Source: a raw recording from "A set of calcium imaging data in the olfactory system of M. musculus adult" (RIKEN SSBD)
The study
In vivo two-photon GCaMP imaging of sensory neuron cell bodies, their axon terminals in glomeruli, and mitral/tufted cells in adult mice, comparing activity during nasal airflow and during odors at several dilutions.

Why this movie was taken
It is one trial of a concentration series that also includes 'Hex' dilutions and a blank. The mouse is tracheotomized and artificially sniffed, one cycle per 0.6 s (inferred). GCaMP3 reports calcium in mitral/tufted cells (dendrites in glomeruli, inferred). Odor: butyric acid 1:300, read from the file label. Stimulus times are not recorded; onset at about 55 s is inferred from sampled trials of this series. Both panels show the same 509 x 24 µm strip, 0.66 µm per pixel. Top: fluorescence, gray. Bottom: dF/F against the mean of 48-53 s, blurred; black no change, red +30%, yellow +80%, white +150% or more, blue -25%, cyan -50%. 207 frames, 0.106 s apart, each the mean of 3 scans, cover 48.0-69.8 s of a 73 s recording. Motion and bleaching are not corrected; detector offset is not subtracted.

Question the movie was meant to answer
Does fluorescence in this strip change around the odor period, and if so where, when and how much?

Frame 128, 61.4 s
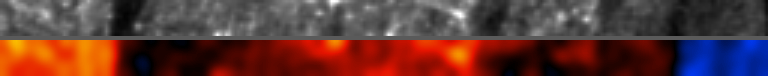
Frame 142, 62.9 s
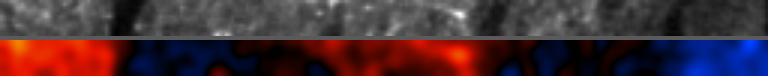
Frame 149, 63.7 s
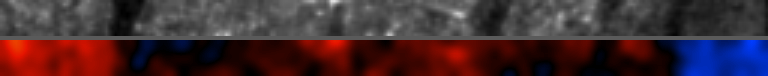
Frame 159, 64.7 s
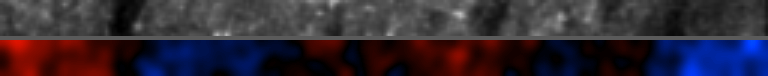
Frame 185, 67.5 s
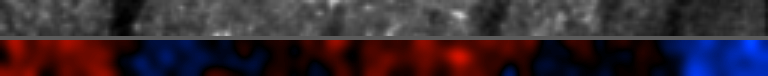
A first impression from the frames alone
Odor leaves a reordered sniff rhythm that persists after most excitation has faded. Seen, from the notes' measurements: before odor the left-end and central glomeruli peak slightly ahead of the tissue left of centre, but afterwards they peak about 0.1 and 0.2 s behind it, cycle after cycle to the end. The 68.0-68.6 s and 69.6-69.8 s frames show the patch before the right end leading. The blank trial kept its order. Inference: lingering odor may add a later pulse to each sniff, inhibition may delay the dendrites, or clearance may be slower. The rhythm could therefore hold a trace of a past odor that average brightness barely shows.

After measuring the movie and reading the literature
Odors leave glomeruli out of step for seconds
In four of four odor trials from one mouse, and not in the single no-odor trial, neighbouring patches of the olfactory bulb kept pulsing with each artificial sniff in a changed relative timing for at least six seconds after the main response, possibly only because some odor was still in the nose.

What could not be tested comes first. There is no airflow trace, odor sensor or sensory-terminal image for this field, so the cause is open. The butyric pattern is one trial, the blank is one trial, and all five movies come from one mouse. The mixing test I had used against a fading remainder depends on the chosen reference, and I withdraw it.

What is seen is solid. With each artificial sniff the patches of the glomerular layer brighten in a set order. Before odor, the patches right of centre (RC, D) peak first, then the left-end and central glomeruli (L, C), then the tissue left of centre (LC). L leads LC by 52-70 ms in 5 of 5 trials.

After butyric acid, L peaks 103 ms and C 177 ms behind LC: shifts of 173 and 229 ms, with all five post windows reversed from all five pre windows. The shifts survive changes of region, gamma, frequency, detrending and window; the pre-odor null is 8 and 6 ms and the blank never exceeds 37 and 40 ms. Scan averaging and excerpting apply to all patches alike and cannot produce this, though the excerpt ends before recovery.

The first reader's account needs narrowing. RC and D led all along. LC itself moved 91 ms earlier against RC, which makes up about half of L's shift. C was late already during odor; L changed again near 62.3 s. L and C are still 15% and 10% above baseline at the end.

Three of 3 Hex trials are also reordered, in the opposite direction (L 60-84, C 61-90 ms earlier against LC). The effect shrinks late in 1:2700 to 47 and 55 ms, only just beyond the blank range. Dose dependence is not established.

Two facts pull in different directions. In Hex 1:2700 L and C are within 3% of baseline yet still shifted, which favours timing outlasting mean excitation; but RC, D and R stay 11-14% suppressed. And in the butyric trial alone even RC and D jumped about 190 (or 410) ms against a fixed clock at onset. A pump slip cannot reorder patches, but a changed airflow waveform is not excluded there.

My leading account is lingering odorant or adapted sensory neurons (about 65%), then a circuit after-effect (18%). 'A trace of a past odor' is thus partly supported: relative timing stays changed, but odor is not shown to be gone. The nearest paper opened, PMC7378796, reports odor-evoked phase shifts; persistence and odor-dependent direction are what is left as new. The presumed source and the 'afterimage' paper could not be read.

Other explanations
1. Circuit after-effect (lasting inhibition or after-depression): about 18%. For: RC, D and R stay suppressed after Hex and R after butyric acid. Against: no direct test; suppression alone does not predict opposite L and C shifts for the two labels.

2. Changed pump timing or airflow waveform in the butyric trial: about 12%. For: clock jump even in RC and D at onset, only in this trial; no sniff trace. Against: a pure clock slip moves all territories together and cannot reorder them, D-RC unchanged, and 3 of 3 Hex trials reorder without a clock jump. A changed waveform cannot be excluded for the butyric trial.

3. Artefact of decay, noise, motion, averaging or display: <5%. For: some L-RC shifts (Hex -41 to -65) lie close to the blank's extreme of -47. Against: L-LC and C-LC exceed the blank range in every trial, plus the tests in a check.

4. Changed blend of signals within a territory (mitral vs tufted, neuropil, out of focus): may be part of any of these. For: the odor-period phase gradient inside C, and C halves differing, 253 vs 209 ms.

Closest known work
Nearest paper opened: PMC7378796 (passages), sniff-locking of sensory neurons and mitral/tufted cells with odor-evoked phase shift in putative mitral cells. Same: odor changes sniff phase. Differs: I saw nothing on phase after odor end. Left as new: persistence for at least 6 s and opposite direction for two odor labels.

PMC8059884 (opened, passages): odorant- and glomerulus-specific latencies of glutamate input, some slow return after offset. Same: peripheral timing diversity and slow tails. Differs: no lasting reorder in passages read.

PMC4672005 (opened, passages): concentration and adaptation change temporal profiles. Differs: odor period only in passages read.
PMC3610170, PMC6397952, PMC5719977: all opened, passages; sniff-triggered summation and dependence on previous odor, not clean-air phase.

Not readable: Patterson 2013 PMC3761593, 'odor afterimage', closest in kind by title. Seen only as a reference: Matsumoto 2009 persistent discharge. Not opened: PMC4585128, habituation from reduced peripheral input.

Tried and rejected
1. Two-component mixing test: reference-dependent or ill-conditioned, withdrawn as evidence. 2. Tissue motion as pump clock: 0.02-0.1 px, barely above off-frequency nulls, undecided. 3. Dose scaling: LC-RC +9, +29, +34 ms from 1:2700 to 1:100, but +9 is inside the blank range (-25..14) and there is one trial per dilution; L-RC flat at -50 to -53. 4. L-RC as a stand-alone measure in Hex: too close to the blank range (-47..23). 5. R phase after butyric acid: rhythm too small, not interpreted. 6. Raw data reduction: frames average 3 scans and the movie is a 21.8 s excerpt. Averaging applies equally to all territories and to blank, and 0.106 s sampling gives 5.7 points per cycle, so it cannot make a territory-specific reversal; it limits fine waveform and hides recovery. The strip is scanned, not projected. Display gamma has no effect (<=1 ms).

